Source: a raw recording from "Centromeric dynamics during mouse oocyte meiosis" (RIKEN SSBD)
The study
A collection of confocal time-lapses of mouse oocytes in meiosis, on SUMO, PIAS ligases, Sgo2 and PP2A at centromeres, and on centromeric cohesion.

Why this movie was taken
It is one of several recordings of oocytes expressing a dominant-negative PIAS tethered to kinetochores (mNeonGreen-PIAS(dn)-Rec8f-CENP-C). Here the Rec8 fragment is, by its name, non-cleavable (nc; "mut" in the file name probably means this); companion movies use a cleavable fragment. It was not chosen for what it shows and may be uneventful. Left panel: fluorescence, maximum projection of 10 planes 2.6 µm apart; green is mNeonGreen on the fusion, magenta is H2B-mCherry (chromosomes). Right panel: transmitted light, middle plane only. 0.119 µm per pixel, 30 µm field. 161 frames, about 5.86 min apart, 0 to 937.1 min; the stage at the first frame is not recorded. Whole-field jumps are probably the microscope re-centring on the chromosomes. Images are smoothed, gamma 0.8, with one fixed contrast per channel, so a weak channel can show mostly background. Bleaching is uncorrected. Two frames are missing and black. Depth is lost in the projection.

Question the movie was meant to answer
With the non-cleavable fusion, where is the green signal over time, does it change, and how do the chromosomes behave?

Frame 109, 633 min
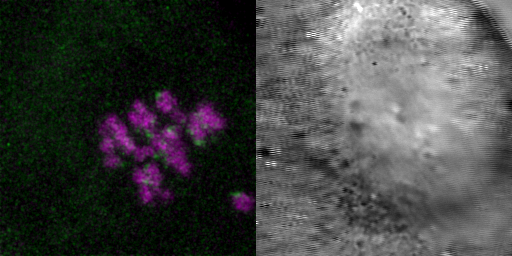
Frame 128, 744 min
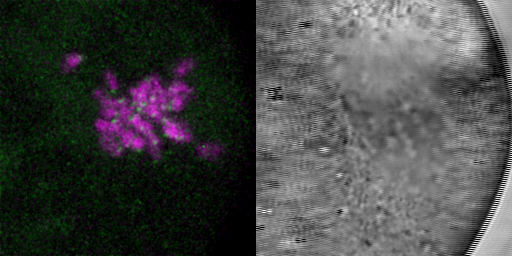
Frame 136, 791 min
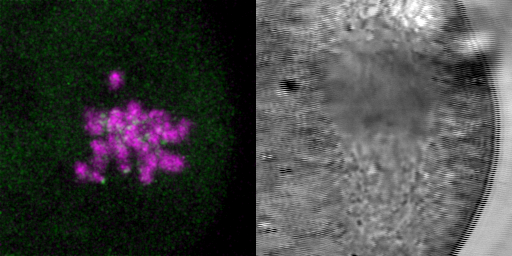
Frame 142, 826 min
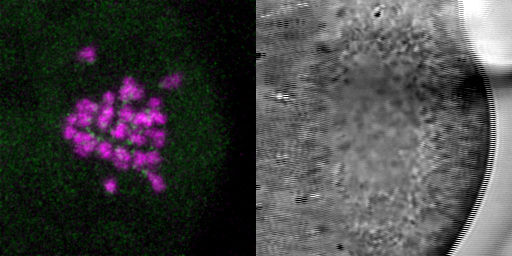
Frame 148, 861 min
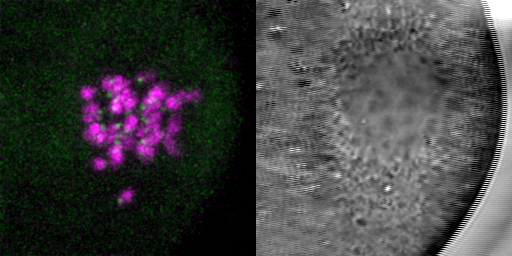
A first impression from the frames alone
Stray meiosis II bodies carry about half a dyad's H2B, suggesting that some sister chromatids parted soon after anaphase I. Seen: small bodies repeatedly leave the group from about 615 min. In the measurements noted earlier, most hold about 2-4% of the retained H2B-mCherry, often 2.5-3%. Isolated bivalents in meiosis I held about 5.5% of the total, so an average dyad should be near 5% and a chromatid near 2.5%. Different bodies at different times give low values, and many are thin single rods. Established: Sgo2-PP2A normally protects centromeric cohesin until anaphase II, and single chromatids cannot bi-orient. Inference: dominant-negative PIAS still tethered after anaphase I may weaken this protection. Small chromosomes, depth and selective ejection of small dyads are alternatives. Body counts do not settle it.

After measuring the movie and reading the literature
Stray egg chromosomes may be single halves
After the first division of one mouse egg, chromosome bodies that stray from the group hold about half the DNA label of an average whole chromosome, so sister halves may have parted too early, but the smallest whole chromosomes are not ruled out and an egg with the releasable version of the protein has strays just as small.

A mouse egg normally holds sister chromatids together by their centromeres from the first division until fertilisation. The first reader saw small bodies leaving the chromosome group in meiosis II and judged that they carried half the label of a whole dyad.

The tests that would settle this cannot be run here: centromeres on the strays are unresolved, only a projection is available, and no fusion-free egg exists. The available control, a cleavable linker, came out against the proposed cause.

The observation itself holds. The retained set is in the egg. Isolated bivalents in meiosis I hold a median 5.56% of the label; isolated bodies in meiosis II hold 2.77% and are 1.8 rather than 3.0 µm wide. Changing gamma, threshold and edge leaves the ratio at 0.45-0.54. Ten of ten linked tracks hold 2.0-3.5%, though they may include the same body more than once. Up to four are out together, so at least four bodies are involved.

The reading as single chromatids is likelier than not, about 0.60. Four random dyads this small would be rare, about 0.001. But selective loss of the smallest dyads survives: the four strays at frame 139 total 12.3%, close to the 13% expected of the four smallest, falling to 10.6% at frame 140, and no track lies securely below the smallest dyad. Raw brightness, 0.44 of a bivalent, would also fit a dyad if label per DNA were constant, which the rising total argues against. Projection matters both ways: overlap and saturation in the group inflate the strays' share, while wide plane spacing and defocus lower it, and nine of ten tracks do have dimmer peaks than the group. Optical loss alone is unlikely but not excluded.

Of five other movies opened, three follow the polar body. In the two eggs, non-cleavable L21 gives ten tracks at 2.8-4.3%, which could be small dyads, and cleavable L19 gives five tracks at 2.1-3.0%. L19's focal green fell much further after anaphase, so these movies do not show that persistence of the fusion matters. L19 is untidy, as polar-body chromosomes overlap its egg set for a time. Polar bodies lean the published way: 3.65% with the non-cleavable linker, 5.3-5.9% with the cleavable one. Sgo2-PP2A was not imaged.

The biology is not new. The source is almost certainly Ding et al. 2018, whose title says that the post-anaphase SUMO pathway maintains centromeric cohesion; I could not open it. The nearest paper opened shows up to four single chromatids scattering in live eggs after REC8 loss. What remains is a rough, one-egg estimate that agrees with the source's claim, and a caution from one cleavable-linker egg.

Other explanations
1. Selective displacement of the smallest dyads, repeatedly (about 0.25). For: the four smallest total about 13%, and the four out at frame 139 total 12.3%; 8 of 10 main tracks have medians at or above the smallest dyad's 2.3%; L21 values fit. Against: 10.6% at frame 140; shares are inflated by group overlap; needs strong size selection, and isolated bodies in meiosis I averaged 5.56%.

2. Optical loss, with a lone body between planes or out of focus, as the whole explanation (about 0.12). For: wide plane spacing, maximum projection, lower peaks in 9 of 10 tracks. Against: the brightest track (relative peak 1.12) still has 3.3%; meiosis I bodies were sampled in the same way and were not halved.

3. As a cause, compatible with chromatids: handling, light, or the fusion acting before anaphase, with either linker (about 0.35). For: L19. Against: L19 is an untidy control, with polar-body chromosomes overlapping its egg set around frames 108-116. No fusion-free egg exists in the set.

4. Ordinary anaphase II: unlikely (about 0.03); strays leave and rejoin for over 5 h without a two-way split.

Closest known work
Nearest opened: PMC12618256 (passages). Same: live mouse eggs with H2B label, up to four single chromatids scattering after cohesin loss. Differs: REC8 degraded directly, chromatids tracked in 3D.

PMC12436617 (passages). Same: single chromatids after meiosis I; cites Ding for SUMO/PIAS. Differs: cause is separase left active.

PMC5454377 (passages): age-related securin loss gives premature sister separation; also 15% of young controls had misaligned chromosomes.

PMC8629431 (passages): cleavage of centromeric REC8 in meiosis I ends protection; background.

Ding et al. 2018 (no PMC id, not opened): almost certainly the source, same conclusion by its title.

Left as new: only a rough label estimate of strays in one egg, and one cleavable-linker egg with equally small strays. Neither is a new biological finding.

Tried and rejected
Body counting: fails, since sets of 20 bivalents give a median of 23 peaks and meiosis II sets 21-24 in main. Green dots per stray: not resolvable. Raw brightness against meiosis I bivalents: fits a dyad, but label per DNA is not constant. L10, L32 and L30 as egg replicates or controls: they follow the polar body. Paired strays across the plate in L21 as sister chromatids: similar values in many frames (frames 131-143), identity not traceable. L27 and L29 not opened (limit of five).

